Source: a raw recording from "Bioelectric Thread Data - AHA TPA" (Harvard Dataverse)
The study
The authors make fibrin threads seeded with human iPSC-derived cardiomyocytes (WTC-GCaMP6f line), meant to carry excitation between pieces of heart tissue. Here they test delivering them by suturing into an isolated, perfused healthy rat heart. One heart received three sutures in turn, so trials are not independent.

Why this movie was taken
One of many repeated trials, not selected for its content. It shows the left ventricle with suture 2 stitched in, no stimuli on the trigger channel. The log entry just before reads "StopPump". Four panels show one field: raw grey left, change right. Top: long-wavelength camera, -dF/F 0-2.5%, bright = depolarised, strongly affected by motion. Bottom: green camera, dF/F 0-10%, square-root scale; it picks up rat action potentials through di-4-ANEPPS (RH237 also loaded) as well as GCaMP6f calcium, which only the human cells can give. Camera order is inferred. 512 frames of 16 ms (averaged from 2 ms), 0-8.19 s, whole recording. Change is against a running baseline (0.4 s top, 1.2 s bottom), so slow drifts are suppressed; lightly smoothed, damped in dim areas. Motion is uncorrected; contraction blocker use is not recorded; pixel size unknown. The suture is not labelled.

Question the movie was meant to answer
Without pacing, what activity, if any, appears in the heart and around the suture, and can it be told from movement?

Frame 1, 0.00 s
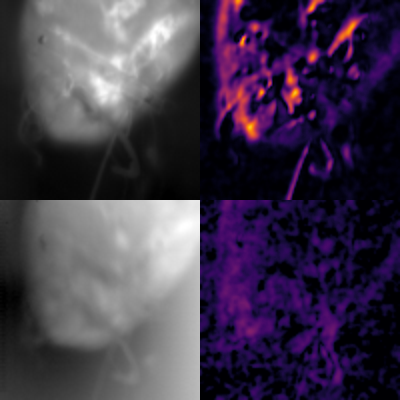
This is the left ventricle of an isolated rat heart, narrowing to its apex, with a fibrin thread carrying human stem-cell-derived cardiomyocytes stitched into its wall. In a healthy ventricle, sodium current depolarises each myocyte and gap junctions pass the excitation on. Calcium entering during the action potential then triggers release from the sarcoplasmic reticulum, and the wall shortens. Without pacing, any beat must come from the heart's own conduction system, an ectopic focus, or conceivably the human cells, which often beat spontaneously in culture. They could drive the rat muscle only if electrically coupled to it, which a freshly placed stitch probably has not achieved. The log's "StopPump" suggests coronary flow may have been halted; if so, the muscle is living on dwindling oxygen.

The heart appears to be moving, or between two positions of a movement, as recording begins. The long-wavelength signal is strongest in patches along one flank and at textured borders, and it also outlines the strands hanging free below the apex, where there is no ventricular muscle to depolarise. The green channel shows only a faint, diffuse rise on that same flank, so some depolarisation there is possible. One frame cannot establish a beat, and nothing yet identifies GCaMP6f calcium from the human cells.

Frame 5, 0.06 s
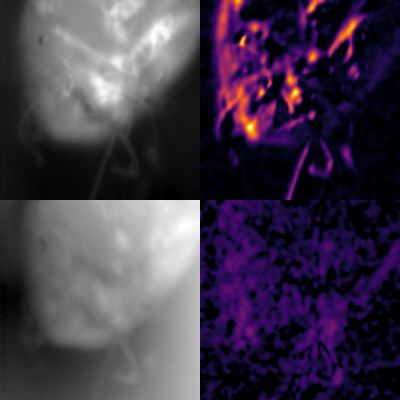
No excitation wave crosses the ventricle in these 64 ms. In healthy rat ventricle a front would cross a field like this within about 10 ms and most repolarisation would follow within about 100 ms, so activation should have altered the pattern from frame to frame. Instead, the long-wavelength patches keep their places and strengthen only slightly on the flank near the apex, and the free strands stay outlined. The wall and strands are therefore probably holding or slowly changing a displaced position rather than twitching quickly.

The faint green-channel rise along that flank thins slightly, but the green signal averaged over the wall is flat, without the steady fall that a repolarising ventricle would show. The muscle is probably already at its resting potential, and the residue is displacement or noise. A weak green signal persists where the strands leave the apex. Human-cell GCaMP6f calcium could last this long, yet the paired edges along the strand favour displacement.

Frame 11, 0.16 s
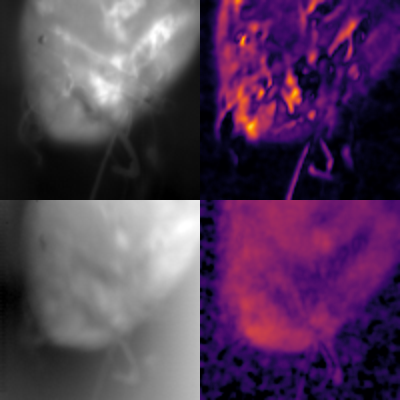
The ventricle fires an unpaced action potential. Over roughly the last 30 ms, the green signal rises faintly over the apex, centre and first flank, then spreads across nearly all the visible wall and is strongest at the apex. The long-wavelength camera gains a diffuse rise over the muscle at the same time, on top of the existing patches. This is probably sodium-current depolarisation: opposite raw intensity changes in the two bands fit the spectral shift of di-4-ANEPPS, and most of the wall brightens within one or two frames, before calcium-triggered shortening could develop.

The apex is brighter but not clearly earlier: in the first faint frame the apex and centre have reached about a quarter of their peak, the upper wall and first flank about a seventh, and the far flank only about a twentieth. The far flank therefore trails slightly, which fits spread across this wall after Purkinje delivery or an epicardial breakthrough; 16 ms sampling of one beat cannot decide. The weak signal at the strand base shows no clear rise ahead of the muscle, so nothing indicates that the human cells started this beat. The weaker central response could reflect poorly responding tissue or bright background fluorescence.

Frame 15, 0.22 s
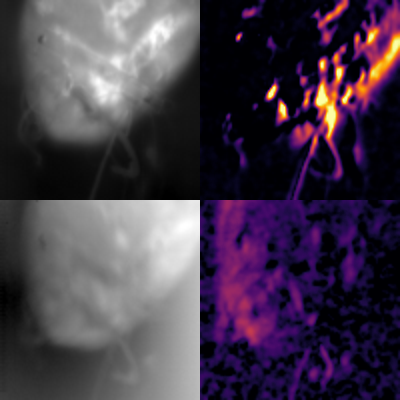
The ventricle repolarises while its wall is carried sideways. The green signal averaged over the wall halves within about 16 ms of its peak and is near baseline by 0.22 s. This fits the brief rat action potential, in which a strong transient outward potassium current repolarises the myocytes early. Over the next 50 ms the long-wavelength patches leave the first flank and intensify along the opposite flank and where the strands enter the tissue, as the strand outlines shift edge, so wall and strands are moving together.

Released calcium should now be activating the myofilaments, and shortening may add to this movement. Contraction alone does not explain it, because the wall had already begun to drift toward the far flank by about 0.13 s, just before the muscle depolarised. Green brightness lingers on the first flank after it has gone elsewhere, so that residue is probably displacement rather than late repolarisation. The strand base shows no comparably strong green rise, so its long-wavelength flare is probably tugging, not human-cell activity.

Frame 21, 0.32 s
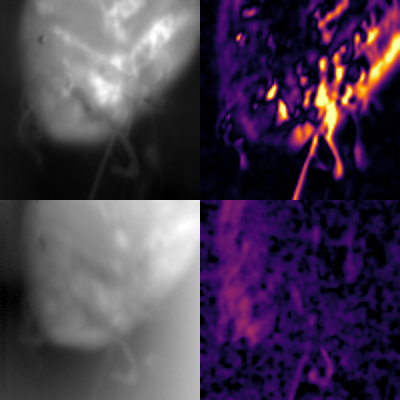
The ventricle stays electrically quiet while its wall finishes the swing and starts back. The long-wavelength signal along the far flank and strands strengthens until about 0.27 s and then begins to fade. In the last 16-30 ms a faint long-wavelength rise spreads across the first flank and central wall. The green signal over the wall stays within about 0.05% of its level between beats, against about 1.5% at the upstroke, so the muscle does not depolarise again; the faint rise is the wall moving back.

The green residue on the first flank outlasts the beat by over 100 ms, far longer than a normal rat action potential, which confirms displacement as the better reading. Calcium-activated crossbridges could still be holding some shortening, since force outlasts voltage in rat muscle, but these frames do not separate it from the sideways swing. The strands show no separate green transient, so nothing indicates human-cell calcium.

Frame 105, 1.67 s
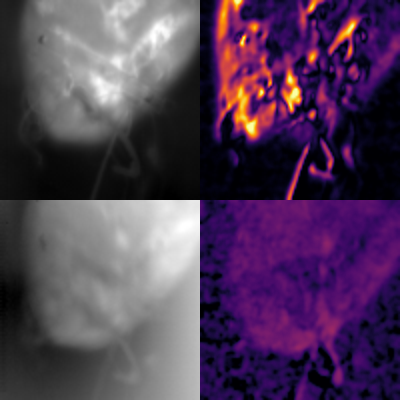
The ventricle keeps a steady unpaced rhythm and has just fired again. After the first beat at 0.16 s, wall-wide green upstrokes come at 0.53, 0.91, 1.28 and 1.65 s and are half gone one frame after the peak. The interval of about 0.37 s (162 per minute) is regular, which suggests one stable pacemaker, though the frames do not show where it sits. Other isolated rat hearts have beaten at about 310 per minute (PMC3953749); cooling or reduced perfusion could slow this one.

The wall and strands swing about once per beat here, but not on a fixed schedule. The turn toward the far flank comes at about 0.43, 0.78, 1.25 and 1.60 s, some 30-130 ms before each upstroke, and one swing is drawn out after 0.97 s. The shortening of each beat therefore cannot start its own swing, although earlier beats may sustain it. Passive movement of the hanging heart, perfusion pulses or atrial contraction could contribute.

Green signal at the strand base precedes this latest beat, but it appears with the far flank as the wall shifts. Displacement explains that better than human-cell calcium driving the heart.

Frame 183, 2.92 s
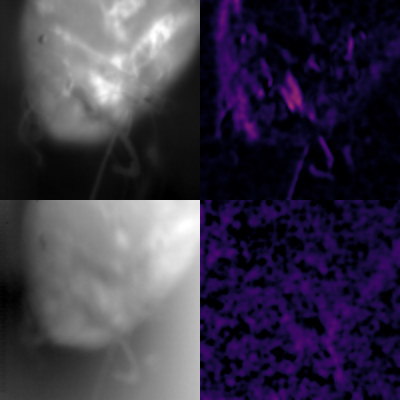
The ventricle is still firing unpaced action potentials, and at 2.92 s it lies electrically quiet between beats, its green signal back at the noise. Upstrokes came at 2.02, 2.38 and 2.77 s, still about 0.37 s apart. The latest again lit muscle across the wall and strongest at the apex, with a diffuse long-wavelength rise there, and faded by 2.84 s, as brief rat action potentials do.

What changed is the movement. The swing shrinks to roughly a quarter of its earlier extent and its interval shortens to about 0.27 s after 2.32 s, while the beats keep their spacing. The upstrokes through 2.38 s fell soon after the wall turned toward the far flank; the one at 2.77 s came after it had reached the far flank, and the wall then swung back. Since beat timing did not change, the swing is not simply this ventricle's shortening. A second mechanical rhythm, such as passive swinging of the hanging heart, perfusion pulses or atrial beating, is more likely.

The strand base shows no green rise before this upstroke and glows faintly only after the swing back, so human-cell calcium remains undetected.

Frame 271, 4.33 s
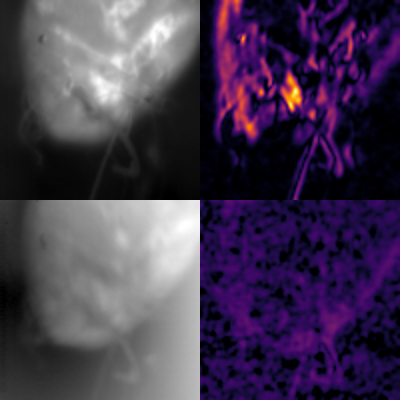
The ventricle is still generating unpaced action potentials, and by 4.33 s it has repolarised again. Upstrokes came at 3.14, 3.50, 3.87 and 4.24 s, with the interval unchanged at about 0.37 s. In the latest, muscle lights up across the wall, brightest at the apex, and most of that green signal is gone by 4.30 s. Excitability and the brief rat-like action potential look preserved, and any halt in flow has not visibly silenced this muscle.

The swing grows again and repeats about every 0.33 s, faster than the beats, so the upstrokes slide later and later in it. The one at 3.14 s falls just after the wall turns from the first flank, whereas the one at 4.24 s falls once it has reached the far flank. A second mechanical rhythm explains this better than contraction alone or changed beat timing. Its source lies outside what these frames show.

The strand base glows in green at 4.01-4.09 s but fades by 4.17-4.20 s as the wall swings, before the upstroke. That tracks displacement, leaving human-cell calcium undetected.

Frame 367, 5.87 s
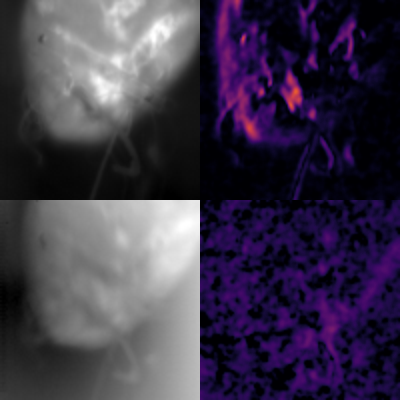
The ventricle is still generating brief unpaced action potentials, with no visible loss of excitability since the last note. Upstrokes come at 4.61, 4.98, 5.34 and 5.71 s, still about 0.37 s apart. In the latest, green signal rises wall-wide within about 16 ms, strongest along the first flank and apex, is half gone by 5.73 s and, apart from first-flank residue, gone by 5.79 s. Any halt in flow has therefore not yet depressed this muscle, though seconds of ischaemia would not be expected to silence it.

The wall was already most of the way to the far flank when it fired at 5.71 s, so this beat's contraction cannot have caused that swing. At 4.98 s it fired with the wall at the first-flank extreme instead. Since the beats are regular, this sliding relation points to a separate mechanical rhythm rather than shifting beat intervals.

At the strand base, green glow appears in the first-flank position, vanishes as the wall swings, and returns faintly at 5.87 s. It follows displacement, so human-cell calcium remains undetected, not excluded.

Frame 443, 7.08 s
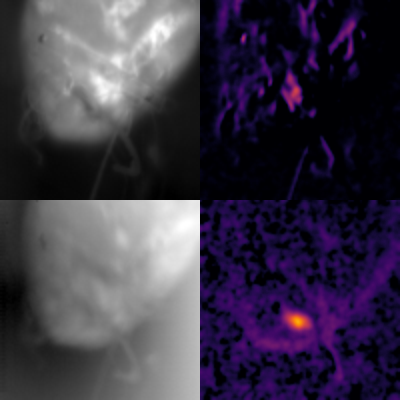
A small group of cells near the apex, just inside where the strands enter the wall, has a calcium transient, probably the human cardiomyocytes reporting through GCaMP6f. The compact green signal starts at about 6.58 s, reaches half its height by 6.67 s, peaks near 6.82 s and is back to half by 7.09 s. Its rise of about 18% is far larger than the rat upstrokes around it, it stays fixed through both wall positions, and it has no matching long-wavelength flare. Neither displacement nor a brief rat action potential explains that, so "undetected" no longer holds. A half-width near 0.4 s fits the slow calcium release and removal common in immature human cells.

The rat muscle fires at 6.08, 6.45 and 6.82 s without changing its 0.37 s rhythm, so the human event neither drives nor resets it. The spot begins about 130 ms after the 6.45 s beat and does not respond to the earlier ones. The cells therefore look uncoupled and probably fired spontaneously, though a delayed rat trigger for this one event cannot be excluded. In rats with human cardiomyocyte grafts, none was coupled two weeks after implantation (PMC4498815), so coupling in a fresh stitch would be surprising.

The swing to the far flank now follows the 6.82 s upstroke, its phase having drifted again.

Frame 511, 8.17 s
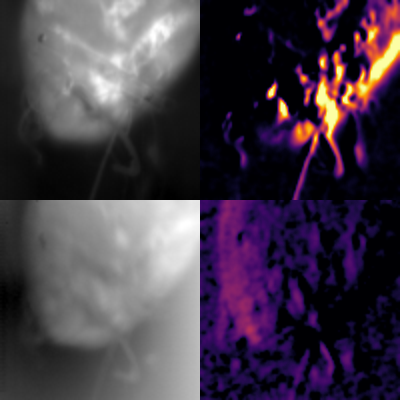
The human cells' calcium signal near the apex dies away, while the rat ventricle keeps beating without it. The GCaMP6f spot falls smoothly to about a tenth of its peak by 7.38 s and is gone well before 7.85 s. The rat muscle fires at 7.18, 7.55 and 7.92 s, and each beat adds at the spot only the brief 1.4-1.7% rise seen there on beats before the transient. No rat beat evokes detectable human-cell calcium, which strengthens the case that the cells are uncoupled and fired spontaneously. Refractoriness could explain the first silent beat or two less well as time passes.

The rat action potential is still brief, its green signal mostly gone by 7.98 s, so excitability persists. The wall was in the far-flank position at least 80 ms before the last upstroke and is already swinging back when it fires. The swings here repeat about every 0.25-0.34 s against a regular beat interval of 0.37 s. That mismatch explains their drifting phase and supports a second mechanical rhythm, of unknown source. The renewed long-wavelength flare at 8.14-8.17 s has no wall-wide green upstroke, so it is movement.

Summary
The rat ventricle fires 22 action potentials without pacing, from 0.16 to 7.92 s, one every 0.37 s (162 per minute) with almost no variation. Its muscle depolarises almost simultaneously, most strongly at the apex, with the far flank a few milliseconds later. The green signal halves within about 16 ms of its peak, as expected of early potassium-driven repolarisation. Excitability persists to the end.

The wall also swings sideways throughout, about 26 times, averaging 0.32 s but varying from 0.24 to 0.46 s, and repeatedly growing and shrinking. Until about 2.4 s there is roughly one swing per beat, with the turn toward the far flank preceding each upstroke; afterwards upstrokes fall at every phase. Shortening alone does not explain it. A much smaller lift of the wall toward the base, roughly a tenth of the larger swings, does follow every beat by about 100-170 ms and is probably contraction.

A compact spot near the strand entry rises from 6.58 s, peaks near 6.82 s, falls by half by 7.09 s and is nearly gone by 7.4 s. It is probably a GCaMP6f calcium transient in human cells.

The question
The movie answers much of it. Spontaneous rat excitation is clear: brief wall-wide green upstrokes keep one regular interval whatever the wall position, so they can be told from movement. Much long-wavelength signal is movement: at 0.22 and 8.17 s it outlines free strands and one flank without a wall-wide green upstroke.

Around the suture, green glow at the strand base follows displacement, but the spot at 6.58-7.4 s persists through both wall positions, rises by about 18% and has no long-wavelength counterpart, so it is probably human-cell calcium. Seventeen earlier rat beats and the later ones at 7.18, 7.55 and 7.92 s evoked no such signal, and the rat interval did not change around it. That argues against coupling in either direction, though one transient, beginning 130 ms after a rat beat, cannot prove it. In another study no human graft was coupled to rat hearts two weeks after implantation (PMC4498815).

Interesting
First, beat and swing are separate rhythms. Recordings of this heart before suturing also show a sideways swing, near 0.38 s, while the ventricle beat every 0.28-0.31 s; the recording before the "StopPump" entry shows one of similar size to this. So the suture did not cause it and it does not simply follow the heart rate. Passive swinging of the hanging heart, nudged by its beats or by dripping fluid, seems likelier to me than atrioventricular block; pump pulses are doubtful if the pump was really off. I am confident of the second rhythm, not its source. Atrial electrograms, pump pressure and a fixed heart would decide.

Second, the human cells fired once in 8 s here, and no such spot appears in the 8 s recording made before it at the same site. That suggests a slow or occasional pacemaker in a small part of the thread, or cells provoked once by stretch or changed perfusion. I am fairly confident that it is calcium and less sure that it was spontaneous. Longer motion-corrected recordings, unlabelled control threads, and pacing of rat and thread separately would test this.

Third, central muscle gave a weaker green upstroke on all beats, though not a later one. This could mark stitch injury or local ischaemia, but fat, uneven dye or scattered light from neighbouring muscle is equally plausible, so confidence is low. Recordings before and after stitching in the same position, contraction block, ratiometric voltage imaging and histology would distinguish them.

